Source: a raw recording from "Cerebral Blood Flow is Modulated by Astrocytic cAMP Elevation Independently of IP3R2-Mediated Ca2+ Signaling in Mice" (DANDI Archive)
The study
The authors ask whether a rise in astrocyte cAMP changes brain vessel diameter, and whether that needs calcium release through the IP3 receptor type 2. In test mice, cortical astrocytes express bPAC, an enzyme that makes cAMP under blue light.

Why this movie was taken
It is one of many recordings and belongs to the control group compared with the bPAC mice; it was not chosen for what it shows. A female C57BL/6J mouse, 11 weeks, under ketamine-xylazine, received blue light from 18.9 to 19.9 s. An even flash then is light leaking into the camera. Somatosensory cortex is seen from above by one-photon macroscope. Left: fluorescence of Pink Flamindo in astrocytes, brighter when cAMP rises; vessels are dark and single cells are not resolved. Right: smoothed brightness change from the first 18 s (mid-grey none, white +12%, black -12%). Blood volume, movement and bleaching also alter brightness; motion and bleaching are uncorrected. The clip is an excerpt (600 of 1600 raw frames), 4 raw frames averaged per frame, 0.8 s apart, 0 to 119.2 s. Scale not recorded; the view may be rotated or mirrored.

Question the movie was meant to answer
In a control mouse, does indicator brightness or vessel appearance change after the blue-light pulse, and if so when and where?

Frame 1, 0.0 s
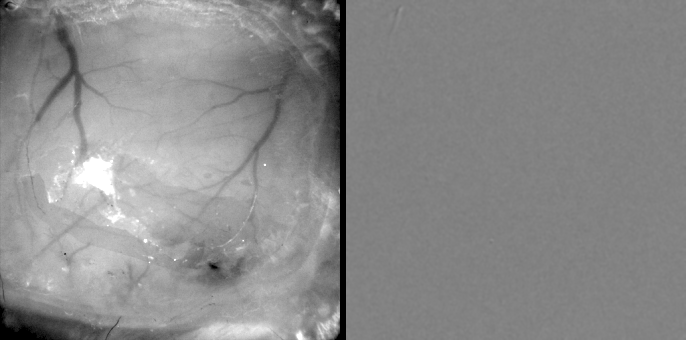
Astrocytes in this mouse's somatosensory cortex are at their resting cAMP level under anaesthesia, as far as Pink Flamindo can show: the change map is almost uniformly neutral, although it cannot give an absolute concentration. Astrocytes tile the cortex and wrap its vessels with endfeet. In them, Gs-coupled receptors, such as those for noradrenaline, drive adenylyl cyclase to make cAMP, and phosphodiesterases remove it. Xylazine is known to suppress noradrenaline release, so this drive is probably low.

Branching surface vessels stand out as dark trees because haemoglobin absorbs light, so dilation or added blood would darken the tissue even if cAMP held steady. Arteries and veins cannot be told apart securely here. The diffuse glow between vessels pools many astrocytes and their fine processes. One very bright patch may be dense expression or autofluorescent, injured tissue, and the dark smudge away from it may be pooled blood; neither can be identified from one frame.

The coming blue pulse tests what light does without the bPAC response. If bPAC is absent, as expected in a control, cAMP should not climb, and any change would point to heating, haemodynamics, bleaching, light effects on the indicator or spontaneous signalling.

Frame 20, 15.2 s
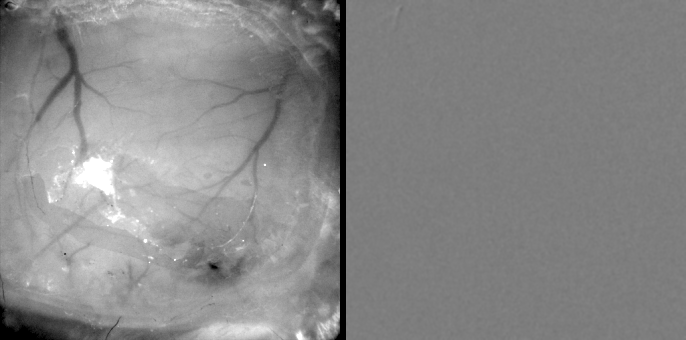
Astrocyte cAMP shows no resolvable rise or local fluctuation in these 15 s before the pulse. Pink Flamindo brightness only sinks very slightly, from just above to just below the baseline mean, by well under a few percent and almost evenly across the cortex. Photobleaching under steady excitation is the likeliest cause, since signalling or blood flow would probably produce patches or follow the vessel trees. A small, slow fall in cAMP or rise in capillary blood volume everywhere could look the same and cannot be excluded.

The surface vessels keep their outline and apparent calibre, so no large dilation or constriction is under way, although pulsation and small arteriolar rhythms would be lost to averaging and resolution. Steady astrocytes fit the low noradrenergic drive expected under xylazine, but do not prove it.

Any response to blue light must therefore break from this gentle downward slope; continued uniform dimming alone would not count.

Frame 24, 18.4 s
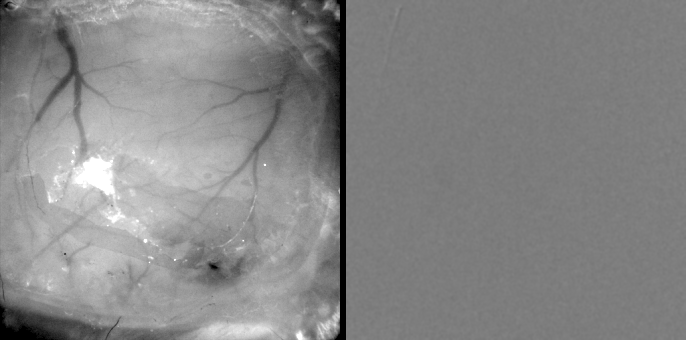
Astrocyte cAMP stays at rest as far as Pink Flamindo can report, and this is the last frame without the light flash, so it serves as the pre-pulse reference. Brightness has slipped by a further 0.1 to 0.2% since 15.2 s, on the same slope of about 2% per minute and without patches, which continues to fit bleaching. The large branching vessels keep their calibre.

The one local feature is a faint line running beside the large vessel trunk. It lies on a vessel: a much thinner one runs there, and it is creeping sideways toward the trunk, by about a tenth of its own width since the start, while the trunk stays put. The line faded and returned because the vessel passed through its average position. It probably lies in the meninges, in a layer that slides over the cortex; dilation would darken both its margins instead.

With tissue and large vessels this quiet, a lasting change of about half a percent after the pulse should be recognisable, though smaller or briefer ones could be missed.

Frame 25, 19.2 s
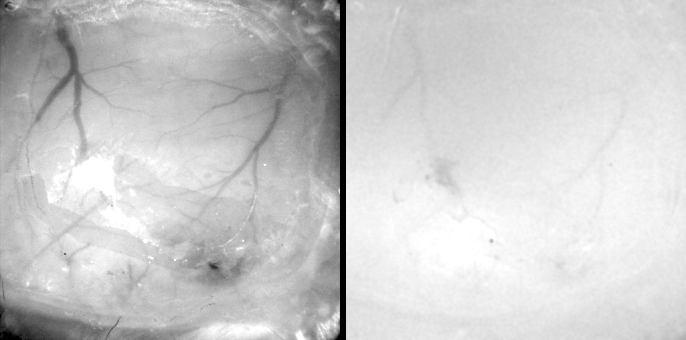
Blue light is now reaching the cortex, and this frame says almost nothing about astrocyte cAMP. The change map jumps within one frame by about 7% over the least affected tissue to beyond the map's 12% limit, with a median near 10%, which fits LED light leaking into the camera; enzymatic cAMP synthesis would probably build up more slowly.

The unevenness looks largely optical too. The gain is greatest beside the very bright patch, probably where the beam is strongest. The patch's core gains less, since added light is a smaller fraction of an already bright signal. Vessels gain slightly less than the tissue around them, probably because haemoglobin absorbs blue strongly; their calibre shows no visible change, so this imprint is not evidence of dilation.

A direct light effect on Pink Flamindo may add to the leak. The indicator is built from mApple (PMC5544736), and the mApple-based sensor R-GECO1 brightens reversibly under blue light, decaying with a half-life of 0.6 to 0.9 s (PMC3586699). Leak should vanish with the pulse, while photoswitching should outlast it briefly and cAMP for longer.

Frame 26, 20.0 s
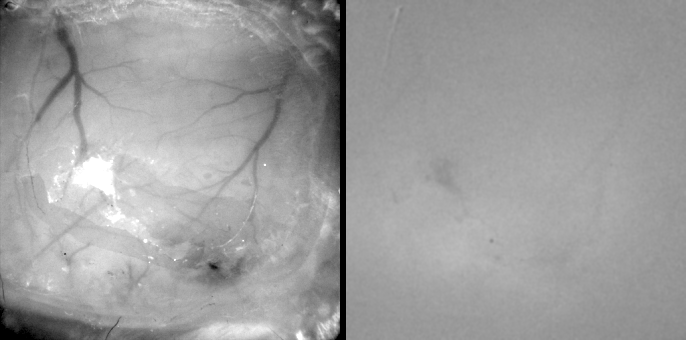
The astrocytes give no clear sign of a cAMP rise as the pulse ends, but their indicator may still be affected by the light. Most of the brightness gain has collapsed within one frame, from a median near 10% to about 3%, ranging from 2% at the margins to 5% beside the very bright patch.

The remaining gain does not simply repeat the flash. At the window's margins it is a quarter of the flash, as expected if one of the four averaged raw frames was still lit. Over the central cortex it is about 40%, leaving some 1 to 2% that leak alone does not explain. That surplus is strongest in the indicator-bright centre, so it probably comes from Pink Flamindo molecules photoswitched by blue light, as in other mApple-based sensors (PMC3586699). A real cAMP rise could have the same pattern at this instant.

The surface vessels show no visible change in calibre, so no large dilation or constriction has begun. Photoswitching should fade within a second or two; a cAMP rise should last much longer.

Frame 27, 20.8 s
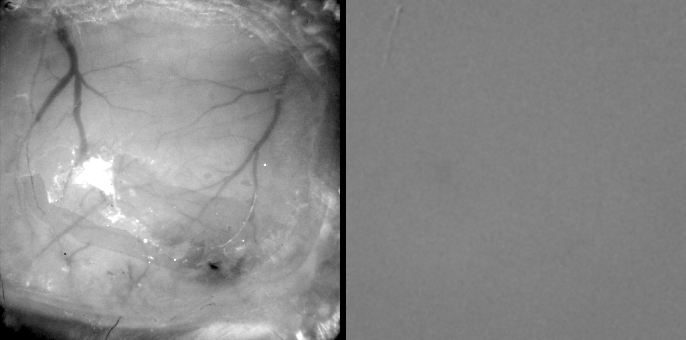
The astrocytes emerge from the blue pulse with a small, fading brightness surplus that probably belongs to the indicator rather than to cAMP. Pink Flamindo is still about 0.4% above its pre-pulse level on average: roughly 0.6% over the central cortex and none at the lateral margin, although the flash was almost as strong there. LED leak or afterglow should have kept the flash's own pattern.

The surplus instead has the pattern of the extra gain at 20.0 s, which fits photoswitched Pink Flamindo relaxing. In a recording of this mouse with a 3 s pulse, the remainder is larger and decays with a half-life near 0.5 s, close to the 0.6 to 0.9 s reported for the related sensor R-GECO1 (PMC3586699). A real cAMP rise should last longer: in a bPAC mouse recorded the same way it stays high for over ten seconds. The bright patch's core shows less surplus, so it looks slightly dark.

The surface vessels keep their calibre and leave no dark outline in the change map, so no large dilation or blood-volume rise has begun.

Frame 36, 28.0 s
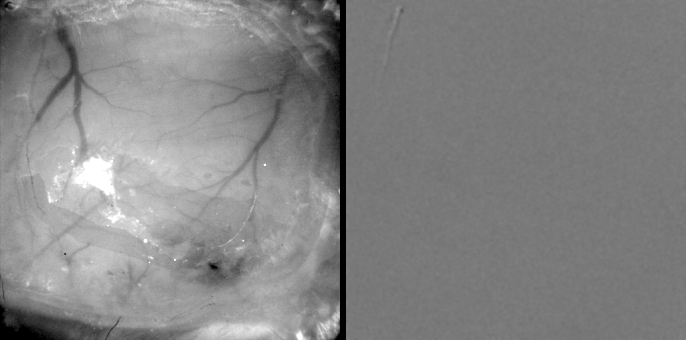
The astrocytes show no lasting cAMP rise in the eight seconds after the blue pulse. The small surplus left at 20.8 s is nearly gone by 21.6 s and not detectable from 22.4 s, the fast decay expected of photoswitched indicator. Pink Flamindo brightness then sinks evenly, to about 0.3% below its level just before the pulse. That is close to the pre-pulse slope and is probably continued bleaching; a small, widespread blood-volume rise or cAMP fall could look similar.

The large surface vessels keep their calibre to within about one percent, so no large dilation or constriction follows the pulse. Blue light alone can dilate arterioles in mice without light-sensitive proteins, while veins do not respond (PMC5290324), so the result is weaker if the thick vessels here are veins.

The thin vessel beside the large trunk has now moved toward it by roughly a fifth of its own width since the start, so its line in the change map persists. The creep was under way, and quickening, before the light came on, so the pulse did not start it.

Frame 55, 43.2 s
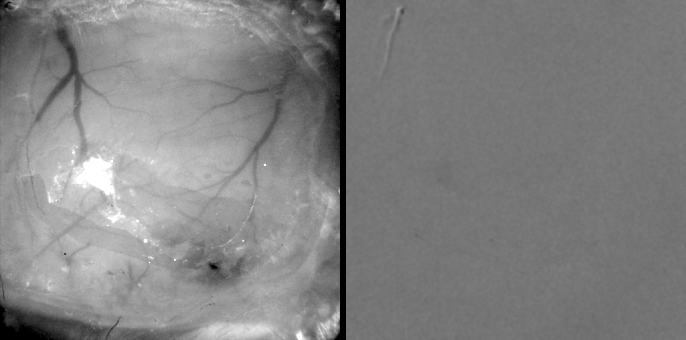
The astrocytes still show no cAMP rise, now 23 s after the blue pulse. Pink Flamindo brightness keeps sinking slowly across the cortex, by about 0.35% over this interval, with no break in pace that would mark a delayed response. That continues to fit bleaching.

One local difference becomes visible: the core of the very bright patch is now about 0.4% dimmer than its surroundings, relative to baseline. This shortfall has grown gradually since before the pulse and without a clear step at the light, so a pulse response is unlikely. Bleaching probably removes a larger fraction there, through stronger excitation or less non-bleaching background, although a local cAMP fall or added blood cannot be excluded.

The large vessels keep their calibre. Averaged over several frames, they have become about 0.1% lighter than the tissue beside them, near the limit of what a single frame shows. The line beside the trunk sharpens into a lighter and a darker edge because the thin vessel there moves on, vacating tissue on one side and covering it on the other.

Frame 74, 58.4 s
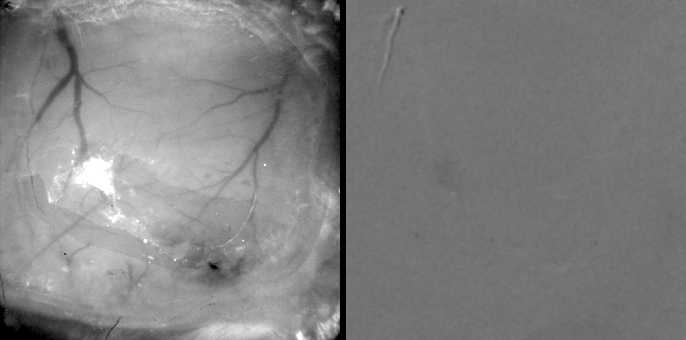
The astrocytes still give no sign of a cAMP rise, now 38 s after the pulse. Pink Flamindo brightness sinks by only about 0.2% across the cortex, still most simply explained by bleaching, with no delayed turn upward.

The core of the very bright patch keeps dimming slowly, to about 0.6% below its surroundings, and the loss becomes crescent-shaped, with a tiny brighter point at the patch's lower margin. Stronger fractional bleaching remains likely, but that pairing suggests slight drift of the patch's sharp edges contributes too.

The large vessels keep their calibre. The large trunk and both its main forks are now about 0.15 to 0.2% lighter relative to adjacent tissue, and the opposite trunk more faintly, continuing the slow trend. The vessels may simply contain proportionally less bleaching indicator; dilation should darken them. The thin vessel beside the trunk has not stopped: it moves sideways by another eighth or so of its width, while the trunk hardly moves.

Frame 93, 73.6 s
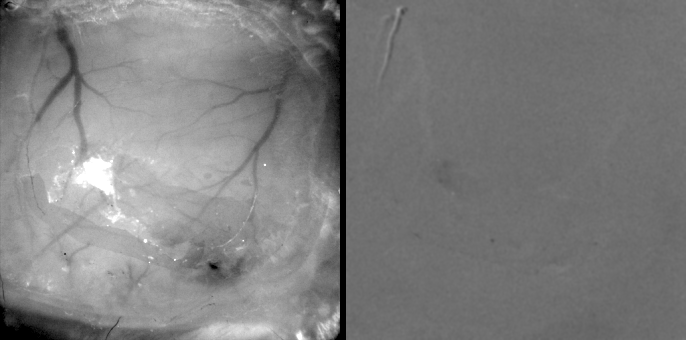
The astrocytes still show no cAMP rise 54 s after the pulse. Pink Flamindo brightness slips by about another 0.3% across the cortex, without a turn upward; bleaching remains the simplest reading.

The vessel trace becomes plain in the change map. The large trunk and its forks go from about 0.17% to 0.3% lighter than adjacent tissue, much of this between about 59 and 66 s, and the opposite trunk follows closely. Calibre changes by less than the few percent that would mark a real dilation or constriction. The darkness of all the measured vessels against the tissue fades by a similar fraction, about 4%, as expected if the surrounding indicator bleaches over a non-bleaching background. A small fall in blood content could add to this, whereas dilation should not. The trend builds gradually and has no onset at the pulse, so there is little reason to link it to the blue light.

The patch core stays relatively dim, the thin vessel beside the trunk keeps creeping toward it, and short streaks near the dark smudge persist, probably from slight movement there.

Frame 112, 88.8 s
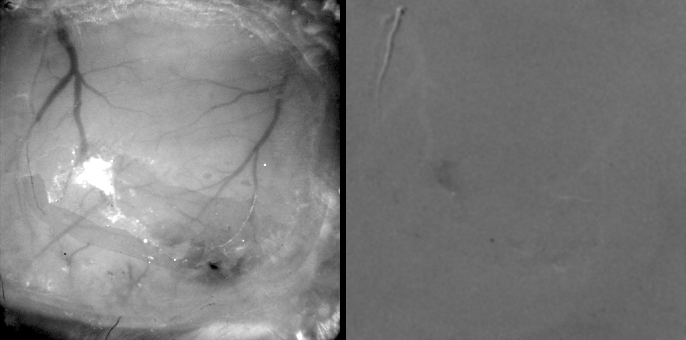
The astrocytes still show no cAMP rise, now 69 s after the pulse. Pink Flamindo brightness falls by about 0.4%, and roughly half of that comes as a small drop at about 85 s, shared by most of the cortex. Bleaching should not step, so a slight change in excitation light is probable, while a small, widespread rise in blood volume is possible; no patch turns upward.

The large trunk, both its forks and the opposite trunk stay about 0.3% lighter than adjacent tissue, so the effect follows the vessel trees. Its strength wavers by less than 0.1%, weaker near 79 and 84 s and stronger near 82 s. Noise, slight motion or small fluctuations in blood content probably ride on a slow bleaching trend. The vessels keep their calibre to within about two percent, and nothing suggests dilation.

The patch core dims a little further, its bright lower point still present. The thin vessel beside the trunk keeps creeping sideways, so its paired edges extend, and a short streak among the opposite trunk's lower branches fits slight movement better than local signalling.

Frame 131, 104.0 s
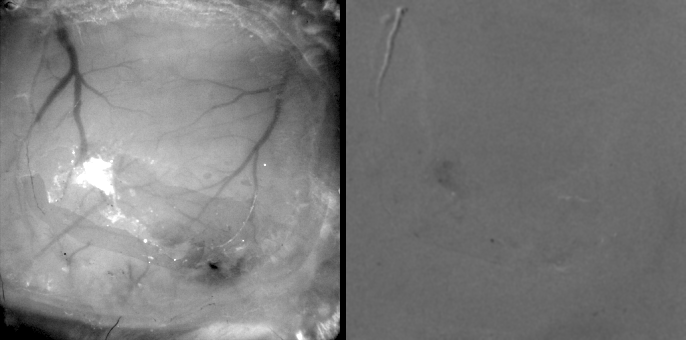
The astrocytes still show no cAMP rise, now 84 s after the pulse. Pink Flamindo brightness falls by only 0.1 to 0.2% over these 15 s, more slowly than before. Coming just after the small drop near 85 s, this pause need not mean that bleaching is running down.

The vessels have paused too. The large trunk and its forks are clearest around 99 s, about 0.4% lighter than adjacent tissue, and back near 0.3% by 104.0 s, with the opposite tree slightly fainter as well. Because the tissue stopped dimming over the same interval, a pause in the vessel trace is compatible with bleaching as its main cause. Small shifts in blood content or slight movement could produce the wavering, but it is close to the noise, and the thick vessels' calibre changes by no more than about one percent.

The bright patch's core stays relatively dim, with its lower bright point. The thin vessel beside the trunk moves on slightly, still without any matching movement of the trunk. Nothing here points to a delayed response to blue light.

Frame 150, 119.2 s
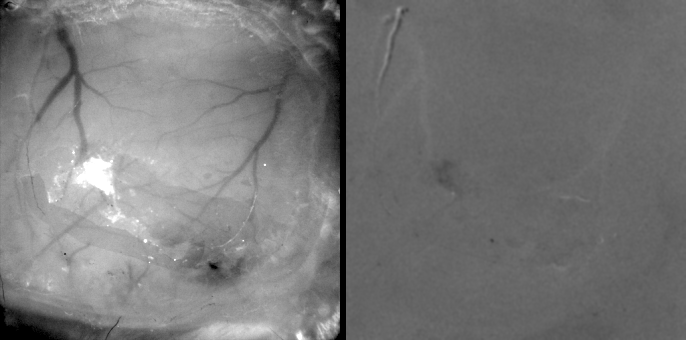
The astrocytes end the recording with no lasting cAMP rise, 99 s after the blue pulse. Pink Flamindo brightness falls by another 0.2% to about 2.2% below baseline, evenly across most of the cortex, and no patch turns upward.

The vessel trace resumes with the dimming. The large trunk and its forks are fainter near 106 and 112 s, and from about 115 s reach their strongest, some 0.45% lighter than adjacent tissue, with the opposite trunk at about 0.35%. All the measured vessels have lost a similar 5 to 7% of their contrast, and most changed width by about one percent or less. Bleaching of the surrounding indicator is therefore the likeliest cause, with blood content or tissue position probably adding the wavering; a slight constriction cannot be excluded, and dilation finds no support.

The thin vessel beside the trunk has moved toward it by half to nearly all of its own width since the start, in a creep that began before the pulse. Overall, only the flash and its brief afterglow are time-locked to the light. That fits a control without bPAC-driven cAMP, though this single uncorrected recording cannot exclude responses well under a percent.

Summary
Cortical astrocytes make cAMP through adenylyl cyclase, driven for example by noradrenaline, and phosphodiesterases remove it. Their endfeet wrap vessels, so a cAMP rise could in principle alter vessel tone. Pink Flamindo should brighten with cAMP, while absorption by haemoglobin outlines the vessels.

From 0 to 18.4 s the astrocytes showed no resolvable cAMP change, only even dimming of about half a percent. The blue pulse raised brightness by about 7 to more than 12% at 19.2 s. At 20.0 s about 3% remained: a quarter of the flash at the margins, as one partly averaged lit frame would give, but about 40% over the central cortex. At 20.8 s some 0.4% was left, again central, and it was gone by about 22 s. The flash fits LED leak; the brief central surplus fits blue-light photoswitching of Pink Flamindo, an mApple derivative (PMC5544736).

The cortex then dimmed slowly to about 2.2% below baseline at 119.2 s, including a small shared drop near 85 s, mostly through probable bleaching. The very bright patch's core dimmed further. The large vessels gradually became up to 0.45% lighter than adjacent tissue, plainly so from about 63 s, without clear calibre change. A thin vessel beside the large trunk crept toward it throughout.

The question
Yes, but only briefly and probably without biology: brightness jumps everywhere at 19.2 s, and a small surplus over the central cortex outlasts the light by one to two seconds (20.0 and 20.8 s). The frames at 28.0 to 119.2 s show no later rise. In the first eight seconds after the pulse the large vessels' widths stay within about one percent. Their slow lightening, along the large trunk, its forks and the opposite tree, has no onset at the pulse, and the thin vessel's creep began before it.

The movie answers the question partly. It argues against a lasting cAMP signal of half a percent or more; a bPAC mouse recorded the same way rises by more than 20%. It also argues against a change of several percent in the large vessels. Smaller, brief or flash-masked changes, and responses of unresolved arterioles, remain possible, and this is one uncorrected recording.

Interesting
1. The indicator itself seems to respond to blue light. The surplus grows with a 3 s pulse in the same mouse and decays with a half-life near 0.5 s, close to the 0.6 to 0.9 s of the mApple-based R-GECO1 (PMC3586699). I am fairly confident, though a tiny, very fast cAMP transient is not excluded. Blue pulses on a cAMP-insensitive mutant, or with the excitation light off, would test it.

2. The vessel trees lighten slowly. All the measured vessels lose a similar 5 to 7% of contrast, and other anaesthetised controls show the same trace, so bleaching over a non-bleaching background is likely; blood content may add the wavering. Haemoglobin-sensitive reflectance and no-pulse recordings would separate these.

3. A thin vessel slides by half to nearly all of its width toward a trunk that stays put. It probably lies in a meningeal layer moving over the cortex; its depth is unknown. Depth-resolved two-photon angiography would show which layer it belongs to.

4. No spontaneous cAMP fluctuation appears across the cortex in two minutes, whereas the same mouse awake varies by a percent or more. Xylazine may be holding noradrenergic drive low, but movement and blood volume also change on waking, and pooled signal could hide single astrocytes. An alpha-2 antagonist, or forskolin as a positive control, would test it.

